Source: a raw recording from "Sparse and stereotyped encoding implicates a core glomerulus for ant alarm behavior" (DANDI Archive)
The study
The authors image the antennal lobe, the brain's first smell centre, in living clonal raider ants (Ooceraea biroi) during odour stimulation. They ask how alarm pheromones are represented across glomeruli and how alike this is between individuals.

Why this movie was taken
It is one of many recordings with alarm pheromones, general odorants or paraffin oil (negative control), collected to compare odours and ants; it was not chosen for what it shows and may be uneventful. This worker, 91-98 days into adulthood and from the unilateral alarm pheromone set, received 3% 4-methyl-3-heptanol from 2.3 to 7.3 s. GCaMP6s in olfactory sensory neuron axons (ObirOrco-QF2, 15xQUAS-GCaMP6s) brightens as calcium rises. Right antennal lobe, two-photon; up is lateral, right anterior, but the picture may be rotated or mirrored. Left panel: fluorescence, dim planes brightened. Right panel: largest rise among planes over the first two volumes, black 0% or less to white +150%; falls are not shown, and movement or depth drift can cause speckle, patches or bright edges. Maximum projection of 8 of 33 planes (35-140 µm deep), so depth is lost; sideways shifts corrected, bleaching not. 40 frames, about 1.2 s apart, 0-47.18 s; 0.385 µm per pixel.

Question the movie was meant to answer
Does calcium signal in the antennal lobe change around the odour pulse and, if so, where, when and for how long?

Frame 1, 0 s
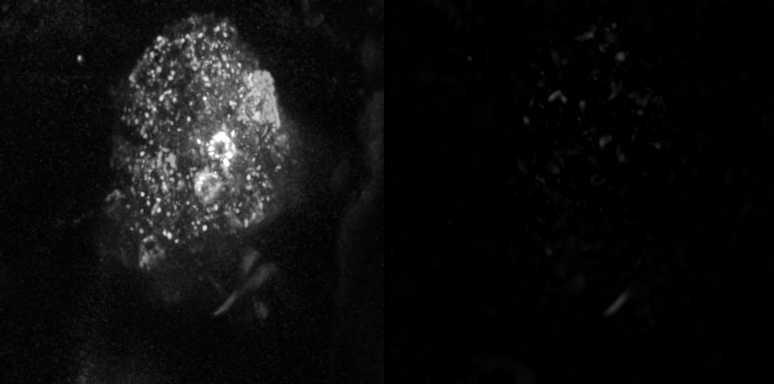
The antennal lobe is at rest, 2.3 s before the alarm pheromone arrives. Olfactory sensory neurons in the antenna send axons into this lobe, where, in insects generally, axons carrying the same odorant receptor converge on shared glomeruli and synapse onto projection neurons and local interneurons. Only the Orco-expressing sensory axons carry GCaMP6s here, so the movie reports calcium on the input side, while the output cells stay unseen. When an odorant opens the receptor-Orco channels, spikes should reach the terminals and let in calcium that drives transmitter release. The 4-methyl-3-heptanol pulse thus asks which glomeruli receive input, and for how long.

Labelled axons already outline the lobe as a dense field of puncta, probably terminals and varicosities. Two ring-like structures near its centre look like glomeruli with axons concentrated at their rims, and the broad bright patch along one edge may be an axon bundle or densely innervated neuropil. Such resting brightness mixes reporter level, axon density and baseline calcium, so it does not mark active glomeruli. The change map shows only faint, scattered specks, with no coherent glomerular rise; since this volume helps define the baseline, that is expected. The streak outside the lobe is probably tissue movement.

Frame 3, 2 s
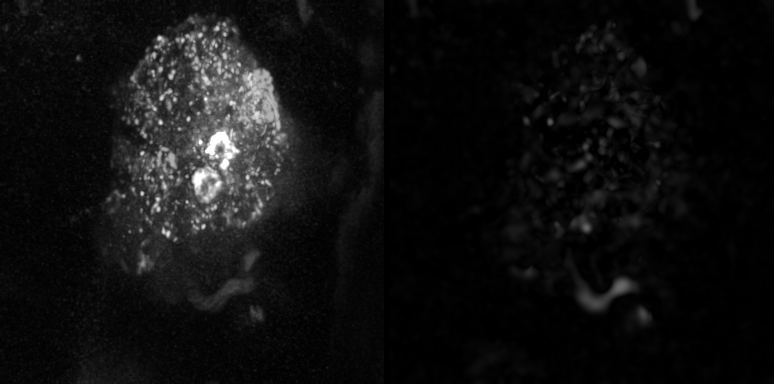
The lobe has just reached the start of the alarm pheromone pulse, and tissue movement probably explains most of the change, with no clear odour response yet. Movement was already under way before the odour: the folded structure outside the lobe went from a straight streak at 0 s to a V at 1 s, although the change map stays quiet there because those two volumes define its baseline. By 2 s the fold is a curve, the small ring near the lobe's lower edge has lost its outline, and many axonal puncta soften or dim. The brain has probably shifted in depth, perhaps because muscles or gut moved, so different axon segments now lie in the imaged planes.

The two central ring-like glomeruli are only a few percent brighter than at 0 s, and the upper one had already gained most of that by 1 s, before the valve opened. This argues against odour-driven calcium in it, and the change map shows no strong rise matching either ring, only weak patches across the lobe. Odour has had little time to reach the antenna and act. A true response should persist within the same glomeruli.

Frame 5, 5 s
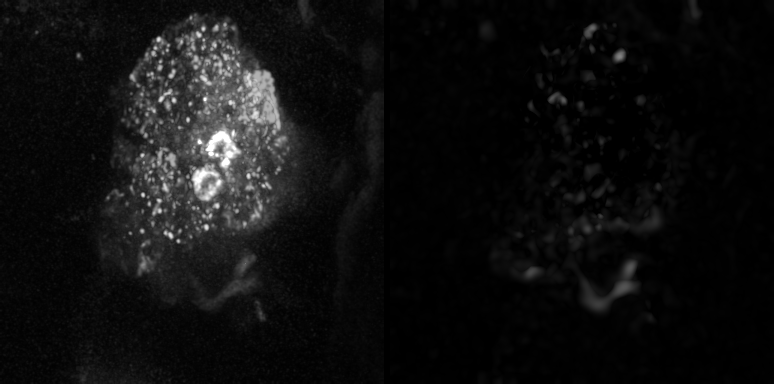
About halfway through the pulse, the sensory axons still show no glomerular calcium response that can be separated from tissue movement. At 4 s, with odour already flowing, the change map becomes quieter and the folded structure outside the lobe nearly returns to its earlier form. By 5 s that structure has curved again, and faint rises line the lobe's lower margin. This back-and-forth suggests the brain is rocking in depth, probably from muscle or gut contractions, since odour-driven calcium should build or hold in the same terminals.

A few small spots in the upper lobe rise at 5 s but were not clear at 4 s, so they could be shifted puncta or the start of very local input. The two central rings stay bright without a matching rise on the map, which weakens the earlier suggestion of calcium entry there. Most imaged glomeruli therefore receive little detectable extra input, though active ones may lie in planes not shown.

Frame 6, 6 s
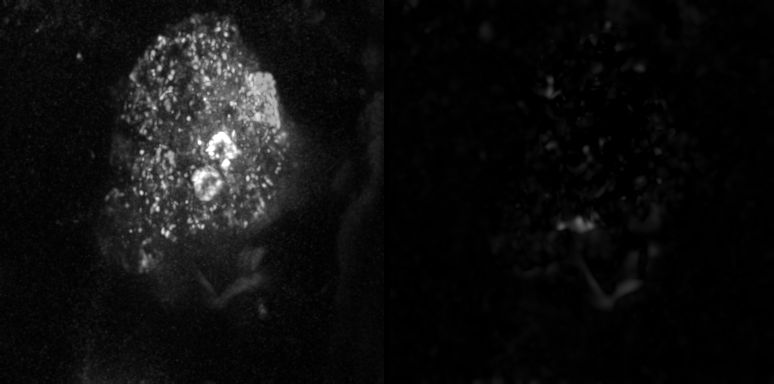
Late in the pulse, one small group of sensory axons at the lobe's lower margin becomes the best candidate so far for an odour response, though movement could still explain it. A compact cluster rises on the change map where only faint spots lay at 5 s, and it strengthens while the folded structure outside the lobe fades. If brain motion alone drove both, they might be expected to change together, so calcium entering the terminals of one or a few glomeruli is possible. Against this, many puncta now look elongated, as if the tissue moved during the scan, and a sharp neuropil edge readily produces false rises.

The upper-lobe spots seen at 5 s have mostly faded although odour is still flowing, which favours shifted puncta over local input there. The two central rings still show no matching rise. Persistence of the lower cluster in the same place, followed by decay after the odour ends at 7.3 s, would support a true response.

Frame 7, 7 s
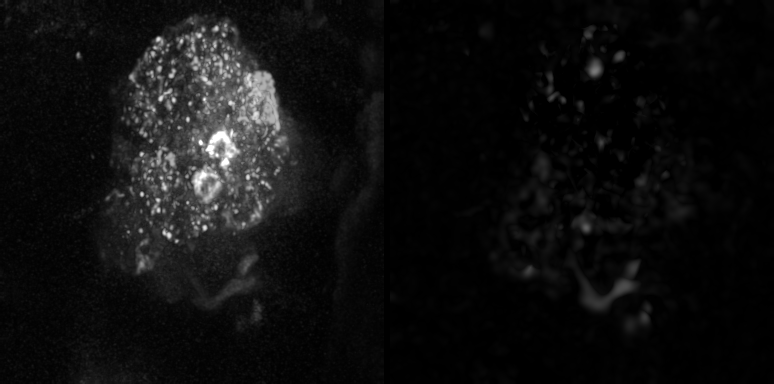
As the valve closes, the lower-margin axons look less like an odour response. The cluster that rose at 6 s has shrunk to one small spot, while the tissue keeps moving: the stretched puncta are compact again, the small ring near the lower edge has regained its outline, and the folded structure outside the lobe has brightened and changed shape. That structure and the lobe probably shift partly independently, so it is an imperfect guide to brain motion. The end of the pulse is not the end of the test, though. In another recording from this ant, with the related alcohol 4-methyl-3-hexanol, the clearest glomerular response only began to rise at about 7 s, so odour-driven calcium may be just starting here.

A new compact rise, about 50% over baseline, appears among the upper-lobe axons. It could be calcium entry into a few terminals or a bright varicosity moving into the imaged planes; one volume cannot separate these. A much fainter rise, under 20%, appears on the lobe's flank beyond the central rings. Diffuse rises in the lower lobe follow no clear glomerular outline, and the two central rings again show no matching rise.

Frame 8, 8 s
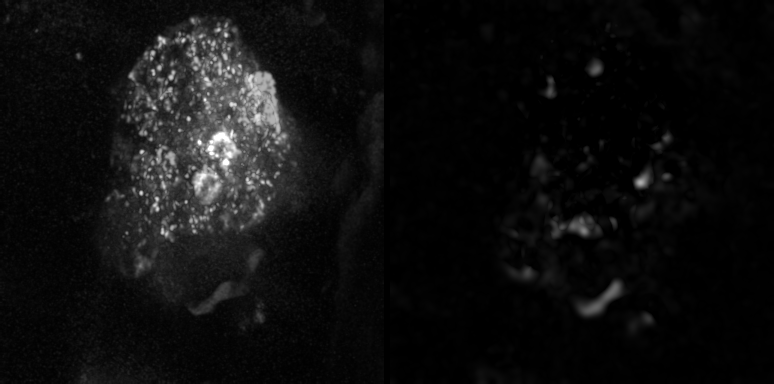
Just after the valve closes, a few sensory terminals on the lobe's flank, beyond the central rings, give the sharpest rise so far and become the best candidate for an odour response. The flank signal climbs from under 20% at 7 s to about two thirds over baseline, in a patch roughly 4 µm across, much smaller than the ring-like glomeruli. Late onset does not count against it: in this ant's 4-methyl-3-hexanol recording a whole glomerulus rises steeply at this same time, and the same group averages response peaks over volumes 9-14, after a baseline of volumes 1-5 [PMC11265976]. Odour travel to the antenna probably accounts for much of that lag. A bright varicosity moved into the imaged planes remains possible after one strong volume.

The tissue shifts in the same volume. The lower-margin axons brighten again into a broad cluster, the small ring near the lower edge loses its outline, the lower central ring looks less hollow, and the folded structure outside the lobe turns from a V into a single streak. A lower-margin rise that comes and goes as the anatomy changes suggests displaced axons. The upper-lobe spot from 7 s remains but is weaker, and neither central ring shows a matching rise.

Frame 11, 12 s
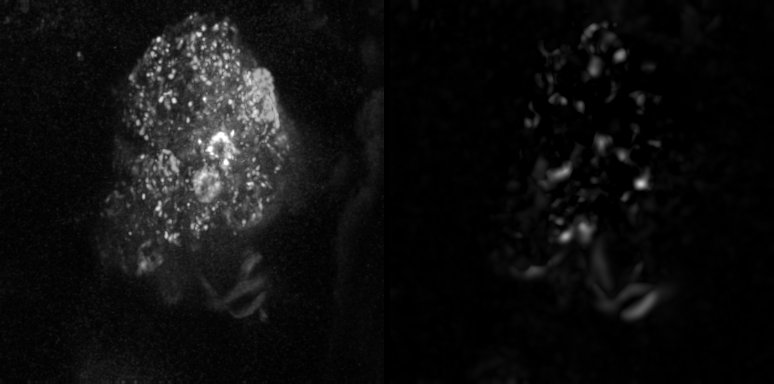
A small group of sensory terminals on the flank now holds a rise in calcium signal, and it behaves as a late odour response would. The patch reaches more than 80% over baseline at 10-11 s and is still above 70% at 12 s, staying in place to within about 1 µm while the folded structure outside the lobe changes shape repeatedly. Its timing matches the clear glomerular response of this ant to 4-methyl-3-hexanol, and a second recording of 4-methyl-3-heptanol from this ant shows a rise at the same site that also begins at 7-8 s. A varicosity held in a new position cannot be excluded, and the patch is too small to be a whole glomerulus, so it probably reflects a few terminals or the edge of a glomerulus between displayed planes. The upper-lobe spot also persists, more weakly.

At 12 s the brain probably makes a larger depth shift. Rises scatter across the lobe together, the small lower ring regains its outline, the folded structure splits into several bands, and the lower-margin cluster breaks into two spots, again favouring displaced axons. Both central rings have dimmed by about a fifth since the start. Such a lobe-wide scatter is unlikely to be glomerular input.

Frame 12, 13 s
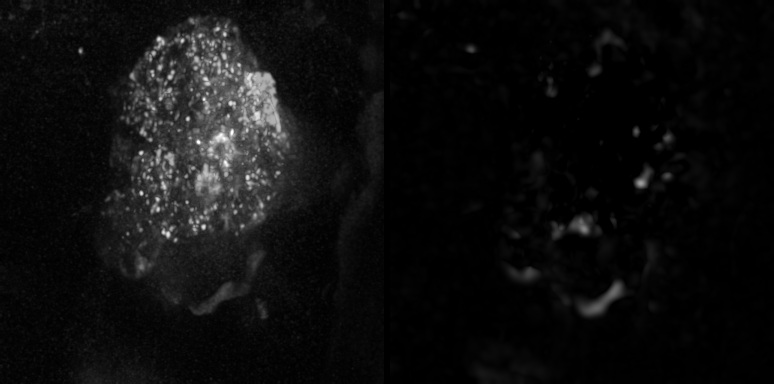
The brain shifts again, and most of the scattered rises across the lobe vanish within one volume. Sensory axons rarely switch off together that abruptly, and GCaMP6s itself usually decays over a good part of a second or longer, so this supports moving tissue over lobe-wide calcium. The folded structure outside the lobe goes from several bands to one curved band.

The two central ring-like glomeruli lose brightness in the same step, from about four fifths to two thirds of their starting level, and the lower one breaks up into puncta. The densely labelled patch on the lobe's edge hardly changes, so bleaching cannot explain the drop. The rings had been dimming slowly since about 7 s, so sensory calcium there could be falling, perhaps through presynaptic inhibition, but the abrupt step together with the break-up points to tissue leaving the imaged planes. The lobe therefore does not simply settle back to where it began.

The flank patch survives this shift too, weaker at a little over half above baseline and more elongated, with a few small new spots beside it. Surviving two tissue positions makes calcium in its terminals more plausible. The lower-margin axons merge into one broad cluster, and the upper-lobe rises are now weak.

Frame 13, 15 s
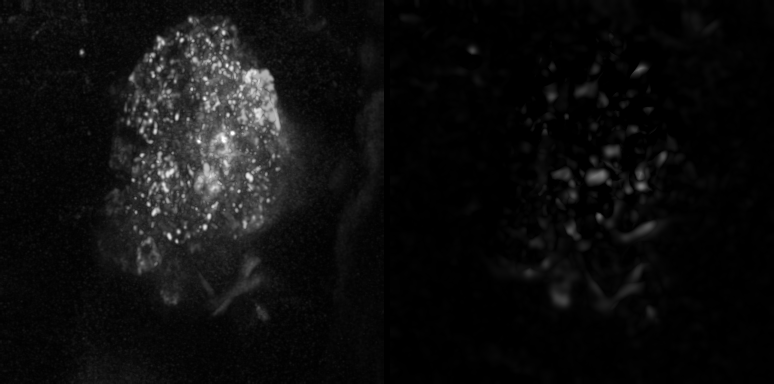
The brain shifts again, into a lobe position unlike any earlier one, and small rises scatter across the lobe. The small lower ring regains its outline and the folded structure outside the lobe splits into bands much as at 12 s, but the puncta do not return to their 12 s pattern, so fold and lobe probably move partly independently. Signals outside the lobe change along with those inside it, and a new streak follows the lower margin. This pairing fits sensory axons moving through the imaged planes better than simultaneous input to many glomeruli.

For the first time, compact rises overlap parts of the two central ring-like glomeruli, the stronger one at the lower ring. Calcium entry there is possible, but each covers only part of a ring and appears with the lobe-wide scatter while both rings as wholes stay about a quarter to a third dimmer than at the start, so displacement is likelier. The broad lower-margin cluster has largely gone, further weakening it as a response.

The flank patch remains close to its earlier place but drops to about a third over baseline, among similar neighbours. Falling calcium and movement out of the planes could both contribute.

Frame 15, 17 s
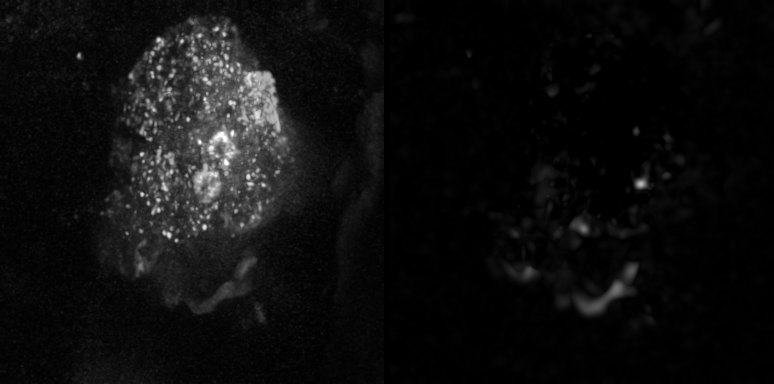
The brain leaves its 15 s position, so the partial rises over the two central ring-like glomeruli look like displaced axons, not calcium entry. Those rises shrink at 16 s and are gone at 17 s, as both glomeruli regain clearer rims around hollow centres. Both rings stay about a fifth to a quarter dimmer than at the start, so the axons are probably not back in quite the same planes, or their calcium is lower.

The lobe-wide scatter fades over the same two volumes, while the small lower ring loses its outline, the folded structure outside the lobe rejoins into one curved band, and the lower-margin cluster returns. That cluster has now come and gone with the anatomy several times, which further supports motion.

The flank patch behaves differently: it stays in place and recovers from about a third to 60% over baseline as the scatter clears. Its dip at 15 s was therefore probably mostly movement, laid over a signal that is already below its peak near 11 s. A slow decline after a peak a few seconds past the pulse is what lingering odour or slow calcium clearance would give. A varicosity shifted by a lasting displacement is still possible, but fits less well.

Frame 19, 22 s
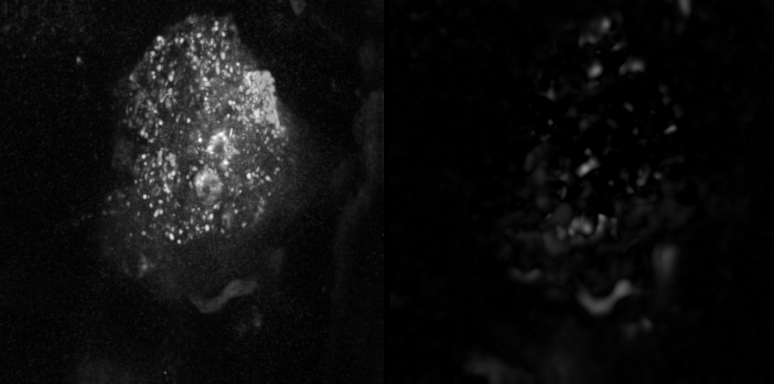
The calcium signal of the flank terminals keeps declining, and a new tissue shift then cuts it sharply. The patch stays in place and eases from 60% over baseline at 17 s to a little over 40% at 21 s, a gradual fall expected of a fading response. Its collapse to a weak, elongated remnant at 22 s coincides with movement: scattered rises spread through the upper lobe, the lower-margin cluster breaks into several pieces, and a diffuse rise appears outside the lobe. The step at 22 s is therefore probably displacement laid over the slower decay.

Part of the tissue also seems to be displaced more lastingly. At 21 s a bright band appears in tissue well outside the lobe, and the upper-lobe spot, which had faded by 18-19 s, jumps back in the same volume. That spot's return so long after the pulse suggests a varicosity moving into the imaged planes.

At 22 s a compact rise also appears between the two central ring-like glomeruli, but it fills neither and arrives with the scatter, so moved axons are likelier than new input.

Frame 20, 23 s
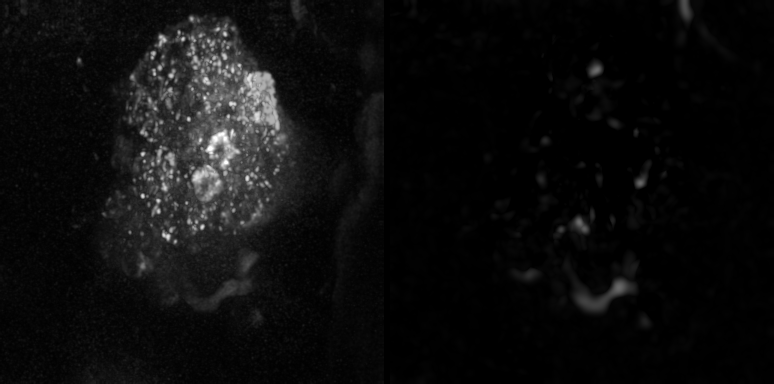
The brain probably leaves the 22 s position, and most of the rises that came with it disappear. Within one volume the scattered signals fade from much of the lobe, the diffuse rise outside it largely goes, and the lower-margin pieces shrink to a small cluster. The compact rise between the two central ring-like glomeruli also vanishes. Both rings stand out, the upper one with a clear hollow centre, yet they remain about a quarter dimmer than at the start, so their axons are not fully back where they began or carry less calcium.

The flank patch recovers to about a third over baseline close to its old place, so its collapse at 22 s was mostly movement. The recovered level falls below that at 21 s, in line with a slow decline of calcium in these terminals, though a varicosity moving partly out of the planes could do the same.

One upper-lobe spot also remains strong after its neighbours fade. It is small, reappeared long after the pulse and came with the lasting displacement outside the lobe, so it does not indicate a glomerular response.

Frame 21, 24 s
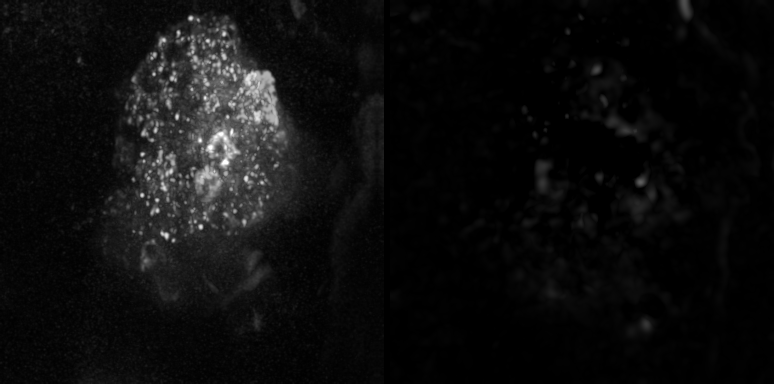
The brain shifts in depth again, and this movement adds only diffuse signals, with no new glomerular input. The folded structure outside the lobe breaks from one curved band into several strands and its strong rise disappears, while the small lower ring regains its outline and the lower central ring loses much of its rim. The strands resemble those seen earlier, but the lobe itself stays closest to its appearance in the neighbouring seconds, so fold and lobe again move partly independently. The lower-margin cluster vanishes in the same volume, once more following the anatomy rather than the odour.

Weak, diffuse rises spread through the lower lobe and past its margin into tissue with few labelled axons, as displaced or out-of-focus tissue would produce. A small elongated patch strengthens on the flank opposite the persistent one, but a single volume during a shift cannot show calcium entry.

The original flank patch holds at nearly 30% over baseline, only slightly below 23 s, so it does not follow every shift. This fits the tail of a slowly decaying response in a few terminals better than motion alone.

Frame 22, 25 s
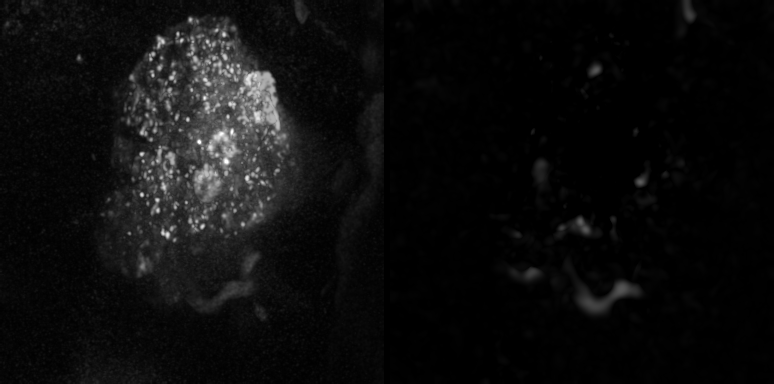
The brain probably swings back from the 24 s shift, and no new glomerular input appears. Within one volume the strands outside the lobe rejoin into a single curved band with a strong rise, the lower-margin cluster returns, and the diffuse lower-lobe rises fade. The small lower ring loses its outline as a compact rise appears at its edge, which fits displaced tissue better than calcium entering its terminals. This is much the same pairing as at 17 s, so the fold and its neighbours seem to alternate between a few recurring positions, perhaps under repeated muscle or gut contractions.

Neither central ring-like glomerulus shows a matching rise, and both remain about 30% dimmer than at the start. Three small signals survive the swing: the original flank patch, the elongated patch on the opposite flank, and an upper-lobe spot that strengthens. The original flank patch differs from the other two in its history, having risen soon after the pulse and declined since to under a third over baseline, so lingering odour-driven calcium is the likelier reading there. For the other two, lasting displacement fits at least as well.

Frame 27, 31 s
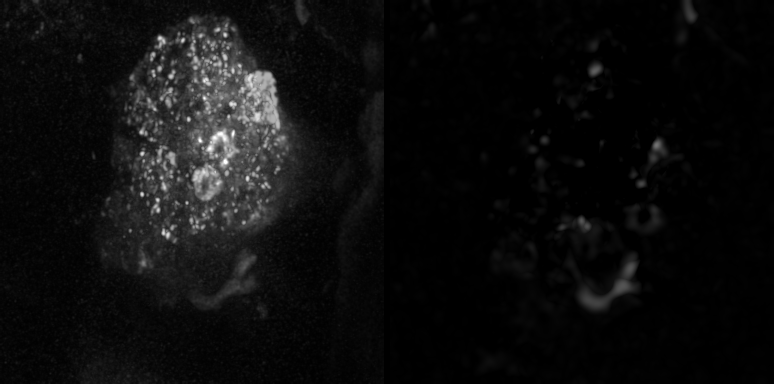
The brain probably keeps rocking between recurring positions, and this brings up the first rise with a glomerulus-like outline: a faint ring at the lobe's lower margin, on the side of the original flank patch. It appears at 28 s, almost vanishes at 29 s, is only diffuse haze at 30 s and returns at 31 s. The compact rise beside the small lower ring is absent at 28 and 31 s but present at 29 s, while the fold outside the lobe gains and loses its upper arm. This alternation, over 20 s after odour offset, fits a glomerulus's axon-rich rim moving through the imaged planes better than repeated calcium entry.

Farther up the same flank, a compact rise builds from 29 to 31 s. Its steadier growth leaves local calcium possible, but gradual drift fits too. The original flank patch continues its slow decline, to under a fifth over baseline, as a fading response in those terminals would. The upper-lobe spot persists, whereas the opposite-flank patch fades. The central rings sharpen without matching rises.

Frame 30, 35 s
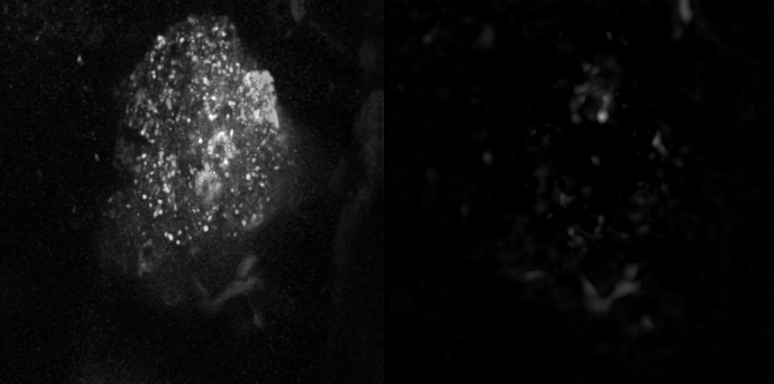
The brain probably shifts again, while sensory axons in the upper lobe show a more gradual rise. A single compact spot there at 33 s brightens at 34 s, and by 35 s it joins neighbours in a broken ring around a darker centre. This growth over three volumes could be spontaneous calcium in one glomerulus's terminals. But it begins about 25 s after odour offset, and the older upper-lobe spot just above fades as the ring forms, so axons sliding through the imaged planes are likelier.

Other structures point to motion too. The faint lower-margin ring is gone by 33 s, weakening it further as calcium. By 35 s the lower-margin cluster breaks up, the folded structure thins into strands, the small lower ring regains its outline and the lower central ring blurs. The original flank patch, down to about 15% over baseline at 34 s, drops to almost nothing at 35 s. The last step may be movement, but it ends a decline that has run since about 11 s. The compact rise farther up the flank shrinks but stays.

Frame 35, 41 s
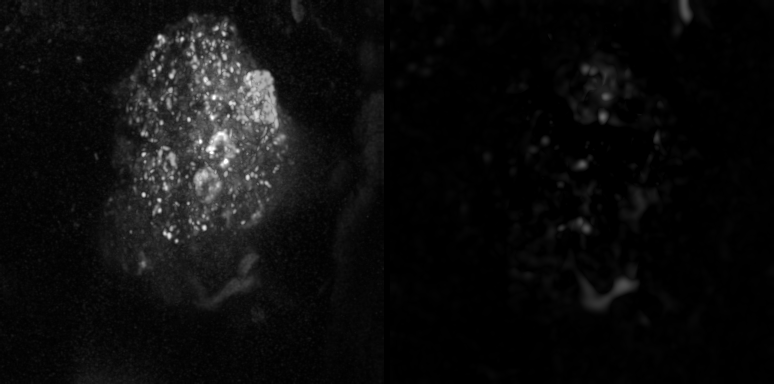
The brain probably keeps rocking, and the upper-lobe axons now look less like one glomerulus with sustained calcium. The broken ring seen at 35 s does not hold its outline: it becomes a diffuse patch with a straight lower edge at 36 and 38 s, a narrow oval at 39 s, and weak scattered rises by 41 s. The compact spot at its lower edge stays in place and dims late, so local calcium in a few terminals remains possible, as does an axon slowly leaving the imaged planes.

The lower-margin cluster and the fold outside the lobe still rise together at 36 s, vanish together at 38 s and recover by 40-41 s, which again points to motion. The original flank patch stays near baseline throughout, so whatever raised the signal in its terminals has ended.

A compact rise between the two central rings strengthens from 38 to 40 s and persists. A weaker one overlapping the lower ring reaches about 20% over baseline near 39-40 s and halves at 41 s, though that ring stays sharp. More than 30 s after odour offset, neither resembles delayed glomerular input.

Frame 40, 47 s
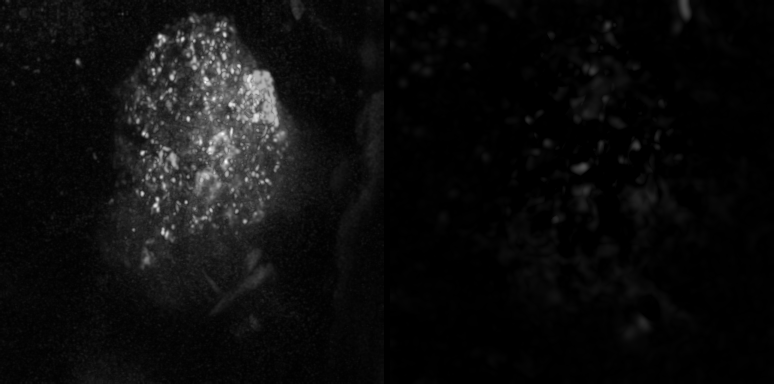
The recording ends with the brain probably still rocking, almost 40 s after odour offset, and the sensory axons show no further glomerular input. The rise in the fold outside the lobe disappears at 44 s, returns at 45 s and is lost again as the fold thins into strands at 46-47 s. The lower-margin cluster outlasts the first loss but goes with the second, so its link to the fold is loose; both changes still fit tissue moving partly independently. The central rings blur by 47 s, ending about 40% dimmer than they began, and the diffuse upper-lobe patch fades.

The compact rise between the central rings is now the steadiest signal, peaking near 44 s and surviving every swing. Spontaneous calcium in a few terminals is possible, but so is lasting displacement.

Across the movie, one small group of terminals on the flank rose at 7-8 s, peaked near 11 s and declined to baseline by about 35 s, which is the course of a late, slowly fading odour response. It covered only part of a glomerulus at most, and movement distorted it. No rise filled a whole glomerulus in this way. Input that was weak, masked by motion or in planes not shown remains possible.

